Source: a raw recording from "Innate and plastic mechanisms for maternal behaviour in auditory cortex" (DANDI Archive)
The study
Mouse pups away from the nest emit ultrasonic distress calls, and virgin females can learn to retrieve them while co-housed with a mother and litter. The authors imaged calcium in excitatory or inhibitory auditory cortex neurons of female mice during tones, pup calls and calls morphed in tempo, to ask how much call sensitivity is innate and how experience and oxytocin shape it.

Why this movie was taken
It is one of many recordings, made at baseline in mouse NV37 (C57BL/6), a pup-naive virgin female, before co-housing. Calls with changed inter-syllable interval were played; sound times are not stored, so no brightness change can be tied to a particular call. One grey panel shows in vivo two-photon imaging of a calcium indicator (type not recorded) in excitatory neurons; a cell brightens as calcium rises with firing. The clip covers 0 to 59.14 s (232 frames, about 0.256 s apart), from raw frames 496-729 of 1220. A centred 3-frame running mean (0.8 s) and 0.9 px smoothing blur fast events. Contrast is fixed (gamma 0.85), enlargement 1.5-fold; motion and bleaching are uncorrected. Scale is unrecorded; the picture may be rotated or mirrored. The excerpt was not chosen for its content and may be uneventful.

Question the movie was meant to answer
Which excitatory cells, if any, change in brightness while morphed pup calls are played to a pup-naive female, and when and how do they change?

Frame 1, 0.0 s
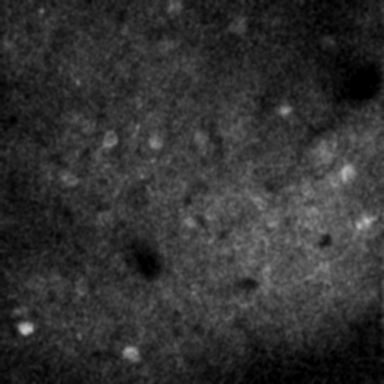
Excitatory neurons of the auditory cortex of a pup-naive virgin female make up this network, each carrying a calcium indicator. When such a cell fires, voltage-gated channels admit calcium, the indicator brightens within a fraction of a second, and the signal decays over roughly a second as calcium is pumped out and buffered. Auditory input relayed by the thalamus, recurrent excitation and local inhibition together decide which cells fire; the inhibitory neurons are not labelled here. Pup calls are trains of syllables, and changing the gap between them tests whether these cells are sensitive to call tempo before any maternal experience.

At this moment most of the population appears to be at low calcium: many somata barely rise above the neuropil, the felt of labelled dendrites and axons between them. A few somata stand out, including two compact ones far from the brightest neuropil and two near its edge. One frame cannot separate recent firing from high resting calcium, strong expression or an unhealthy, filled cell. Some dimmer cells show a rim around a darker centre, as expected when indicator is excluded from the nucleus, which suggests healthy expression. The unlabelled dark gaps are probably blood vessels, and the uneven neuropil probably reflects patchy expression or vessel shadowing.

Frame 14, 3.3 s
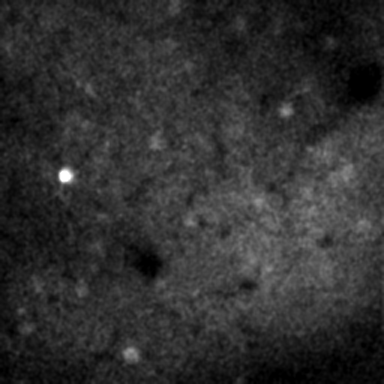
One excitatory neuron now carries most of the visible activity, while others recover. Beside or overlapping a faint soma, this cell brightens by 0.5 s and stays moderately elevated, then flares between 2.8 and 3.3 s. Two steps suggest a little firing followed by a stronger burst, whose added spikes bring in calcium faster than it can be cleared; averaging blurs the exact onset. A thin forked process lights faintly beneath the soma by 3.3 s, as expected if spikes travel back into a dendrite and open calcium channels there. Its neighbours do not flare with it, so this is not a population-wide response, and a call cannot be assigned as the trigger.

The brightest soma at the start loses more than half its signal within 2 s, which favours decay after earlier firing over permanent filling. The two somata at the neuropil's edge also dim, but a rimmed cell disappears by 0.5 s and a small dark gap softens, so slight focal movement may contribute. Two other bright somata hold steady, probably reflecting strong expression or high resting calcium. A thin arched process near the large dark gap becomes clearer around 2.3 s, either dendritic calcium or a focus shift.

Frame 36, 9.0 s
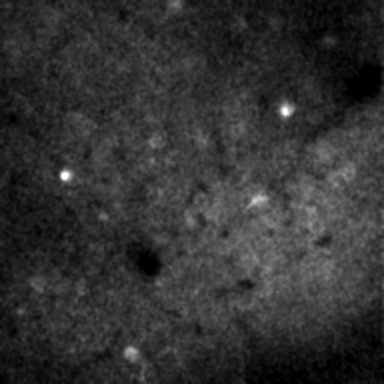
Activity passes to two other excitatory elements while the first neuron recovers, so firing here is sparse and staggered. The first cell stays intense through 5.1 s, drops by 6.1 s, yet remains well above its surroundings at 9.0 s. That outlasts a single brief burst, so it probably kept firing, although display saturation may hide the start of its decline.

At the neuropil's edge, a faint spot strengthens slightly from about 5 s, then flares between 7.2 and 7.9 s and dims by 9.0 s. Its tapering extensions light up with it, suggesting spikes invading a soma and proximal dendrites, or a dendrite crossing the plane. The soma near the large upper dark gap, steady until 7.9 s, then brightens sharply by 9.0 s: its earlier glow was a baseline from which it can still fire, not a filled cell's fixed brightness. Stable neighbours argue against focal drift. Shared auditory drive with different delays, or spontaneous firing, could explain this sequence.

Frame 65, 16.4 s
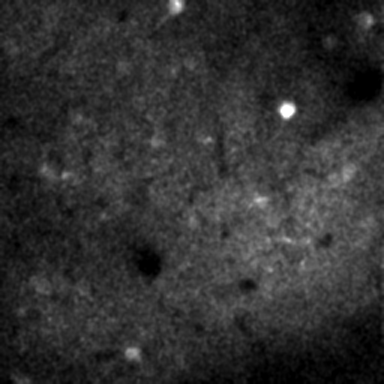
Several excitatory neurons become active within about 2.5 s of one another, after a partly quiet stretch with one earlier flare. The soma at the field's top edge brightens between 9.0 and 9.5 s and has lost about half that signal by 11 s, a brief burst followed by calcium clearance. From 10 to 13.8 s the soma near the large upper dark gap dims too, then it flares past its earlier peak by 15.1 s and is still saturated at 16.4 s, so it probably fired a stronger or longer burst. The top-edge soma flares a second time by 15.1 s, more strongly and together with a thin process, probably a dendrite invaded by back-propagating spikes, and is already dimming at 16.4 s. By then a soma beyond the dark gap has brightened, and the neuropil-edge element has rekindled after fading.

The first neuron has lost most of its signal by about 12.8 s and settles close to its surroundings by 16 s, so its long glow was reversible activity. Thin processes and a small bright spot light briefly around 11 s and again between about 14.5 and 16.4 s. The surrounding tissue pattern barely changes then, which favours calcium in dendrites or axons. This clustering hints at shared input, auditory or internally generated, yet most cells stay quiet.

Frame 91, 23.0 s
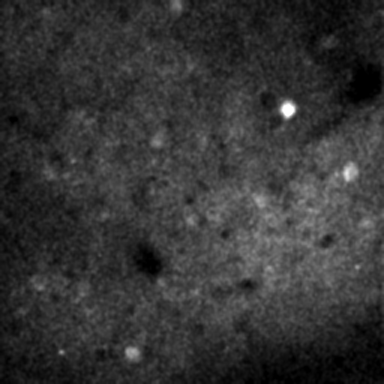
The cluster of firing gives way to recovery, then a few excitatory neurons become active again. One more cell joins at 17.4 s: a soma inside the bright neuropil, at the field's edge, flares together with an elongated process and fades to near background by 23.0 s. Curved processes nearby show only around then, when the tissue also shifts slightly, so focus may add to dendritic calcium. The soma beyond the dark gap and the neuropil-edge element dim over several seconds, consistent with falling spike rates and calcium clearance. The top-edge soma also dims, but brightens again between 19.2 and 20 s, as does a small soma in the same upper part of the field, and both fade by about 21 s. With the tissue steady then, brief bursts in both are likely.

The soma near the large upper dark gap declines slowly until 22.0 s, too slowly for a single brief burst, so it probably kept firing at a lower rate. It flares again by 23.0 s, while another neuropil soma, rising since about 20 s, reaches its peak so far. Their different rises suggest partly independent drive, with repeated bursting a property of this one cell; steady neighbours argue against a focus change.

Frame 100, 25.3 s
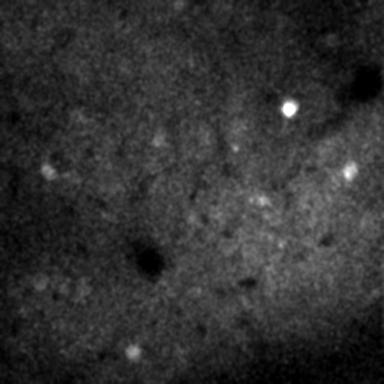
One more excitatory neuron becomes active while the repeatedly bursting cell stays at high calcium. A soma faint at 23.0 s, far from the bright neuropil, brightens by 23.6 s, peaks around 24.1-24.6 s and is only partly recovered at 25.3 s. A brief burst followed by calcium clearance would explain this time course.

A thin process rising from this soma is clear until 24.6 s, and could be a dendrite invaded by its spikes. A V-shaped process and a tiny bright spot elsewhere rise and fall with it, peaking near 23.9 s and nearly gone by 25.1-25.3 s. Both sites also lit near 15 s, and the surrounding tissue pattern holds steady through this rise, so brief calcium entry into dendrites or axons is likelier than a focus shift, although a slight local shift cannot be excluded. Their shared timing hints at common drive, but does not show that they belong to one cell.

The soma near the large upper dark gap remains saturated, so any decline is hidden; the neuropil-edge soma beyond it stays elevated, suggesting continued firing.

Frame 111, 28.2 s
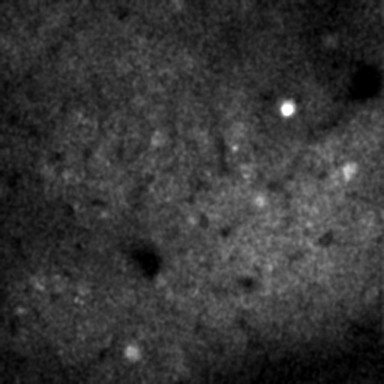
The excitatory network is mostly recovering, with one neuron still at high calcium and no new strong somatic burst. The soma that fired around 24 s, far from the bright neuropil, falls most of the way by 25.9 s and blends into its surroundings by 28.2 s, as expected for calcium clearance after a brief burst. The neuropil-edge soma dims more gradually and stays elevated, suggesting continued, weaker firing. The repeatedly bursting neuron remains saturated about 5 s after its last flare, but its saturated core is starting to shrink after about 27 s. Its firing is probably tapering, though slow clearance from a very high level could contribute.

A tiny spot, too small for a soma, brightens at 25.3-25.9 s, falls to about half within 1 s and brightens again more weakly near 28 s. Two more appear near the steady lower soma at about 25.6 s and fade by 27 s. These could be dendrites or boutons; the shared first onset also fits the slight tissue shift around 26 s, but the spot's second rise favours local calcium. A neuropil soma rises modestly around 27.1 s, perhaps weak firing. Fine rimmed outlines at 28.2 s are not evidence of activity by themselves.

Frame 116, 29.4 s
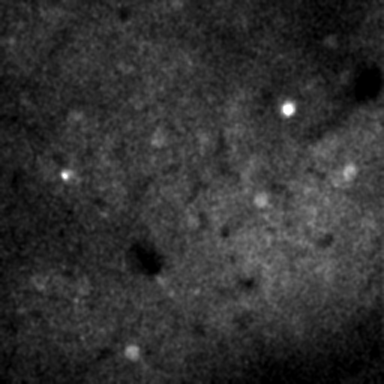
The first neuron fires again, on the side of the field away from the bright neuropil, after about 13 s near its surroundings, while the rest of the network stays quiet or keeps recovering. The soma that flared at 3.3 s is faint at 28.9 s, lifts slightly by 29.2 s and is intense by 29.4 s, as expected when a burst of spikes admits calcium, though averaging blurs the onset. The brightest part is a compact point with a dimmer shoulder, probably part of this soma together with the faint cell beside it. Its return shows that the cell was silent rather than lost from view or damaged, and that the same neuron can be recruited repeatedly.

The surrounding tissue pattern stays steady across the onset, so a focus change does not explain the flare. The fine rimmed outlines fade and a few thin processes become faintly visible, which are weaker changes that may reflect slight movement. The repeatedly bursting neuron remains saturated over a shrinking core, and the neuropil-edge soma dims slightly, both consistent with slow calcium clearance or tapering firing.

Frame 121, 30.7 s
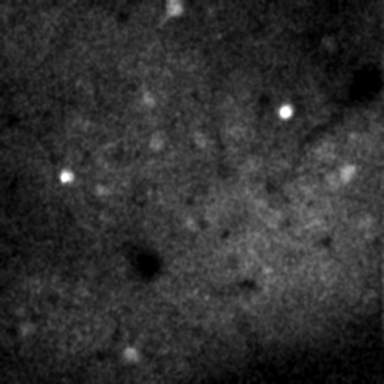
The network recruits the top-edge excitatory neuron again while the first neuron stays at high calcium. The top-edge soma emerges at about 30.2 s and brightens through 30.7 s, with a tapering process lighting beside it, as it did near 15 s. Repeated firing with spikes invading a dendrite is the likely explanation, though tissue displacement may also bring more of this edge cell into view.

The first neuron now fills a rounded, soma-sized profile, and its sustained brightness suggests continued firing, but saturation hides smaller changes. Its forked process is much fainter than during the flare near 3 s, consistent with a weaker burst. The repeatedly bursting neuron is also still saturated.

A neuropil soma fades from about 30.0 s and is lost by 30.7 s. Calcium clearance could contribute, but the tissue pattern changes most on the first neuron's side of the field and several faint somata appear elsewhere around then, so a focus shift probably explains much of these weaker changes. Another soma, the brightest at the movie's start and long dark, begins to reappear from about 30.2 s, so either renewed firing or the new plane could explain it.

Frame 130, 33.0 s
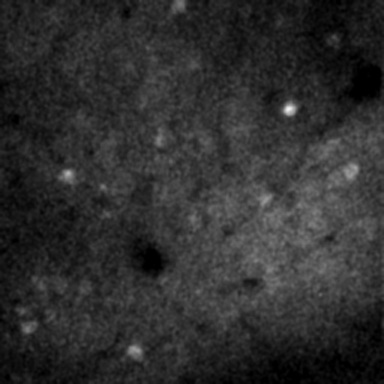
The active excitatory neurons are now mostly recovering, as calcium clearance overtakes entry. The first neuron, which flared again at 29.4 s, dims steadily from about 31.2 s and is moderate by 33.0 s, when a broader soma profile replaces its intense spot, so it has probably slowed or stopped firing. The repeatedly bursting neuron keeps a shrinking saturated core until 32.8 s, then visibly falls by 33.0 s. Its calcium was therefore already declining before this drop, and a focus change could contribute to the last step.

The top-edge soma loses brightness and its process fades, consistent with recovery, but tissue displacement also carries it toward the edge. The neuropil-edge soma now shows a rim around a darker centre, as expected for nuclear exclusion of indicator.

The soma that was brightest at the movie's start, dark since about 10 s, climbs to about half its initial level by 32.0 s and holds much of it, with a rim around a darker centre. Renewed firing is possible, but the tissue plane differs throughout this interval, so focus may have returned the cell to view. Inside the neuropil, a small element emerges at 32.8-33.0 s and is equally uncertain.

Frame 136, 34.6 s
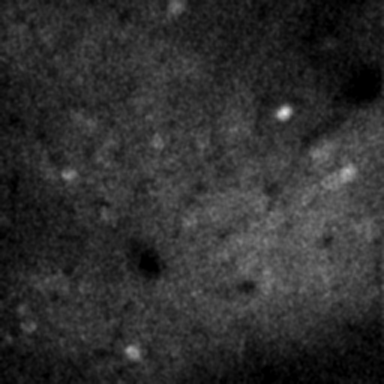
The excitatory network stays mostly in recovery, with no new strong burst clearly separable from tissue movement. The repeatedly bursting neuron dims until 33.5 s, partly rebounds by 33.8-34.1 s without regaining its level at 32.8 s, and is falling again by 34.6 s. A few more spikes could have raised its calcium, but the neuropil-edge soma brightens at the same time, just as the tissue shifts. Focus may therefore explain both dip and rebound, on top of a real decline.

Beside the neuropil-edge soma, a rimmed neighbour becomes distinct by 34.3-34.6 s, probably a resting, nucleus-excluding cell moving into the plane. The small neuropil element fades from about 33.8 s and is lost by 34.6 s, so it did not begin sustained firing. The first neuron continues to dim gradually, consistent with calcium clearance after its burst at 29.4 s.

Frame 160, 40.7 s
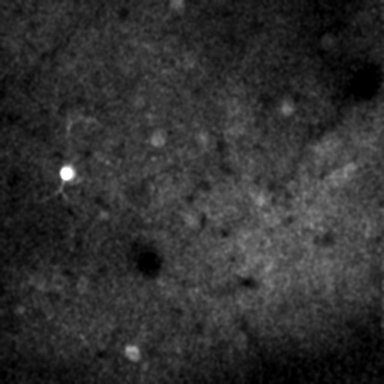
The first neuron fires for a third time, much more strongly than at 29.4 s, after almost complete recovery. Its calcium falls until it is barely above its surroundings by 38.7 s, rises slightly by 39.7 s, and saturates the soma by 40.7 s. Thin branches now radiate from below the soma in the same fork that lit faintly near 3 s, and an arched process lies in line above it. Spikes back-propagating into dendrites, which open calcium channels there too, would probably explain this. The fork reappearing with a strong burst, and showing only weakly with the smaller one at 29.4 s, supports dendrites of this cell. The arch is not visibly joined to the soma, so its origin is less certain. Focus alone is unlikely to produce so large a flare while other somata stay steady.

Meanwhile the repeatedly bursting neuron drops markedly by 36.6 s and stays dim, so its long high-calcium state was reversible; its firing has probably fallen and clearance now dominates. The neuropil-edge soma also fades gradually. A rounded soma in between becomes clearer from about 37.6 s, but the tissue plane shifts around 37 s, so focus probably contributes.

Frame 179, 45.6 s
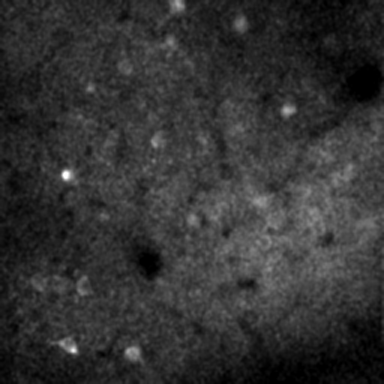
The first neuron passes into recovery while a group of other excitatory neurons becomes active within about 2 s. Its arched process is lost by 41.5 s and its lower branches fade by about 42.2 s, ahead of the soma, which has shrunk to a compact bright core with a dimmer shoulder by 45.6 s. Thin dendrites may clear calcium faster because they have more membrane per volume, but the soma is saturated and the branches barely exceed background, so they would drop from view first anyway.

The soma near the large upper dark gap flares from 42.2 s, peaks near 42.8 s and slowly fades, while a soma below the top edge brightens briefly at 42.8 s. A soma near the top edge then rises from 43.0 to 44.0 s and dims, and a smaller one in the same part of the field peaks at 44.3 s. A soma near the steady lower cell, dark at 43.5 s, is bright by 44.3 s with a tapering process, falls by half at 45.3 s and brightens again by 45.6 s. That suggests two short bursts, with spikes entering a dendrite. The surrounding tissue changes little, so these are probably real bursts, and their clustering hints at shared input. Faint rimmed somata that flicker elsewhere are probably resting cells crossing the plane.

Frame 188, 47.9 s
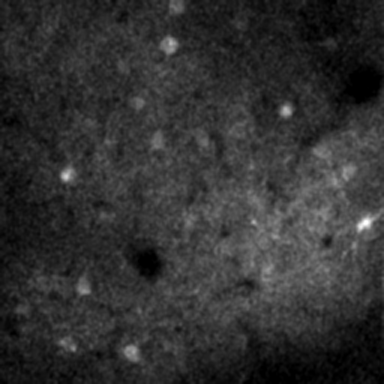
Bursts in three excitatory neurons lead into a stronger response in another, inside the bright neuropil at the field's edge. The rimmed soma above the two lower cells flares by 46.1 s, with calcium signal around a darker nucleus, and has lost more than half of its gain by 47.6 s, as expected for a few spikes followed by clearance. The tapering cell near the steady lower soma reaches its brightest at 46.1 s and falls to about half by 47.1 s, so its second burst was the larger. The soma below the top edge, which brightened briefly at 42.8 s, climbs from 45.3 s and stays high to 47.9 s. Its rise begins before any clear tissue shift, so sustained firing is the likelier cause.

The edge soma lifts at 47.1 s and is intense by 47.6-47.9 s, together with a process running outward and finer branches nearby, probably dendrites invaded by spikes. Its position and shape suggest the cell that flared at 17.4 s is firing again.

The soma near the top edge that peaked at 44.0 s keeps fading, consistent with clearance. From about 47.6 s the tissue plane shifts, so the first neuron's broadened profile and some of the fine neuropil detail may be focus effects.

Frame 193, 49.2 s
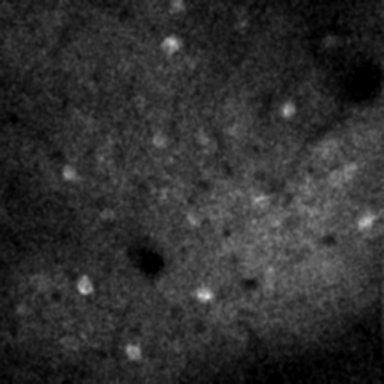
Activity shifts from the field-edge neuron to several other excitatory neurons. The rimmed soma above the two lower cells, which had lost more than half of its 46.1 s gain, brightens from 48.1 s, peaks around 48.6 s and is starting to dim by 49.2 s. It has probably fired a second short burst; the signal is again strongest around a darker nucleus, as expected for a healthy cell. The soma below the top edge peaks at about the same time, 48.4-48.9 s, suggesting further firing on top of its earlier rise. A soma barely distinguishable at 48.4 s, beyond the large lower dark gap toward the neuropil, emerges at 48.6 s and is bright by 49.2 s. The plane shifts around 48 s and may help reveal it, but its continued rise afterwards favours firing.

The field-edge soma dims from about 48.1 s and its outward process fades, consistent with calcium clearance. A row of bright points within the neuropil strengthens at 48.1-48.4 s and is nearly gone by 48.6 s, either brief calcium entry into a dendrite or axon, or a process crossing the plane. The tapering lower cell and the first neuron keep fading.

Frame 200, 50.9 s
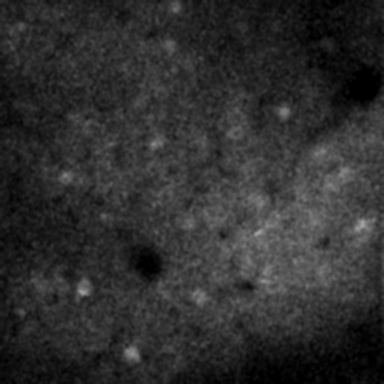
The excitatory network falls back toward low calcium, with no clear new somatic burst. The soma beyond the large lower dark gap is still bright at 49.9 s, drops steeply by 50.4 s and is a faint, diffuse profile by 50.9 s. A brief burst followed by calcium clearance fits, although the tissue plane changes from about 50.7 s and may hasten its loss.

The rounded soma below the top edge fades smoothly from about 49 s, losing nearly half its signal by 50.2 s and most of it by 51 s. Much of this decline precedes the main plane change, and its even course fits calcium clearance after a burst. The rimmed soma above the lower cells falls more slowly over the same period, so cells differ in how quickly their firing stops or their calcium is removed. The steady lower soma holds most of its signal, so the loss is not a uniform dimming.

Within the neuropil, one short process disappears by 50.2 s and another appears by 50.4 s and persists, probably different neurites entering the plane, though dendritic or axonal calcium cannot be excluded.

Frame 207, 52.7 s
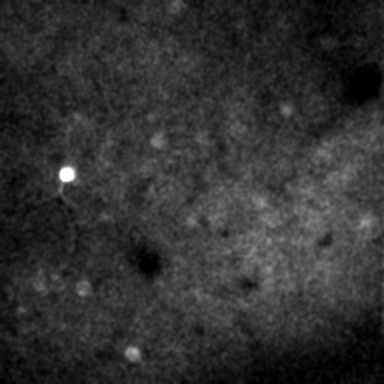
The first neuron fires strongly again, its fourth flare, while no other soma flares with it. Its calcium lifts slightly at 51.5 s, is clearly raised at 51.7 s and saturates the soma by 52.2 s, where it stays. A forked process beneath it shows by 52.0-52.5 s and a long descending branch by 52.7 s, matching the fork seen with the strong flares near 3 and 41 s, which supports dendrites of this cell. Back-propagating spikes cross dendrites in milliseconds, so this gradual appearance probably reflects calcium accumulating over a burst, or focus. The last three flares are roughly 11 s apart and could reflect recurring input, including sound, but about 26 s separated the first two, so a regular rhythm is not established.

The tissue plane also changes around 51 to 51.7 s: a nearby soma becomes rounder, a small dark gap appears, and the short neuropil processes and the faint soma beyond the large lower gap are lost. Such shifts probably explain these weaker changes, but not a flare this large with its dendrites.

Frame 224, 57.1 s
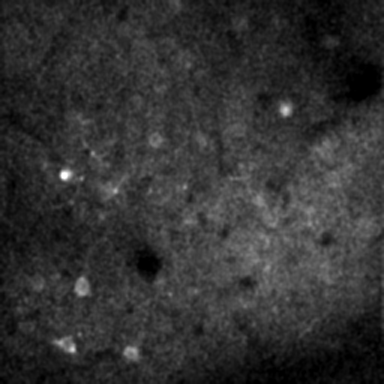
Activity passes from two recovering neurons to at least three others. The repeatedly bursting soma near the large upper dark gap climbs from 53.3 s, peaks near 55 s and dims by 56.3 s, fitting a new burst followed by calcium clearance. The first neuron loses its long branches by about 53.5 s but keeps a saturated soma until 55.6 s, then shrinks to a compact core, much like its recovery after 40.7 s.

Between 56.6 and 57.1 s, the tapering cell near the steady lower soma reappears brightly, and the rimmed soma above it brightens around a darker nucleus. In the same half second a soma not seen active at this strength before, between the first neuron and the middle of the field, lights with a process running from it, and bright points appear close to the first neuron. The soma near the top edge that fired at 44 s also begins to rise. The surrounding tissue pattern hardly changes, so near-simultaneous bursts from shared input, auditory or internal, are more likely than a focus shift. The bright points are probably calcium in dendrites or axons, whose parent cells cannot be traced, and slight focal movement may still add to them.

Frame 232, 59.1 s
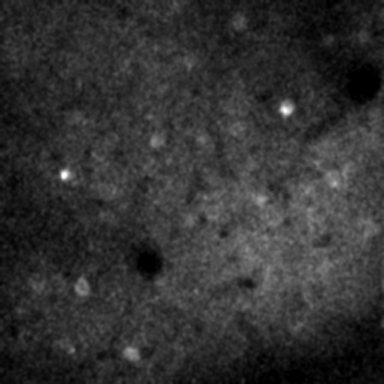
The excitatory network clears calcium from its latest group of active neurons, while the repeatedly bursting cell begins to rise again. The tapering lower cell stays bright to 57.3 s, has clearly fallen by 57.9 s and is almost lost by 58.9 s. The rimmed soma above it dims over the same period but keeps its outline and darker nucleus, and the mid-field soma fades with them. Brief bursts followed by clearance fit all three, and the steady lower soma holds its signal. Bright points near the first neuron's compact core last until about 58.4 s and vanish by 58.9 s, so different neurites lose their signal at different times.

The soma near the large upper dark gap is lowest between 57.6 and 58.4 s, then brightens through 59.1 s, probably from renewed firing. The soma near the top edge that fired at 44 s peaks again at 57.9 s and fades slowly, so a second, smaller burst is likely. A neuropil soma emerges around 58.1 s, which could be weak activity or a plane change. Activity thus remains sparse, in loose clusters and single-cell bursts, with no population-wide response visible.

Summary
Excitatory auditory cortex neurons combine thalamic input, recurrent excitation and local inhibition. When they fire, calcium enters and the indicator brightens, then dims as calcium is cleared. In this pup-naive female, activity stayed sparse and mostly staggered. One neuron far from the bright neuropil flared four times, at about 3, 29.4, 40.7 and 52.2 s, with the same branches lighting beneath it in the three strongest. The soma near the large upper dark gap flared at about 9, 15 and 23 s, stayed high until about 33 s, fell by 36.6 s, then rose again near 43, 55 and 59 s. The top-edge soma flared near 9.5, 15, 20 and 31 s. Loose clusters of several cells formed near 15-17, 43-46 and 57 s. A rimmed soma lower in the field brightened at 46.1, 48.6 and 57 s. Most cells remained near resting calcium, and no population-wide response appeared, in keeping with sparse sound responses in awake rat auditory cortex (PMC2214813). Focus shifts, clearest at 31-37, 48 and 51 s, probably explain many weaker changes then.

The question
This movie answers the question partly. It shows which excitatory cells change and how: about fifteen somata rise, mostly within about a second, then decay over seconds, and a few stay high far longer. The soma near the large upper dark gap is moderate at 0.0 s, saturated at 25.3 s, dimmer at 49.2 s and rising at 59.1 s. The rimmed soma, barely visible at 0.0 s, is bright at 49.2 s. The steady lower soma holds its signal throughout, so the larger changes are not uniform brightness drift. Without sound times, the movie cannot show that calls or their tempo caused any of this; spontaneous firing remains possible.

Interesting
1. One neuron flares at about 3, 29.4, 40.7 and 52.2 s. The flares and the cell's identity are fairly certain. The last three are about 11 s apart, which could reflect repeated stimulation or a slow internal cycle, but the first gap of about 26 s argues against a simple rhythm. Aligning the full recording to stimulus times, and comparing it with silence, would test this.

2. The soma near the large upper dark gap stays at high calcium from 23 s to about 33 s. Its saturated core shrinks steadily after about 27 s, so tapering firing, or slow clearance from a very high level, could both explain it; saturation and focus shifts leave the choice open. Unsaturated, motion-corrected traces with cell-attached recording would separate the two.

3. The same fork of branches lights with the first neuron near 3, 40.7 and 52.2 s, and only weakly with its smaller flare at 29.4 s. This suggests spikes invading its dendrites, more strongly with larger bursts. Confidence is moderate. The branches disappear before the soma recovers, but the soma is saturated and they are faint, so faster dendritic clearance is not shown. Faster volumetric imaging with a calcium-independent structural label would show whether the branches belong to this cell and brighten without moving.

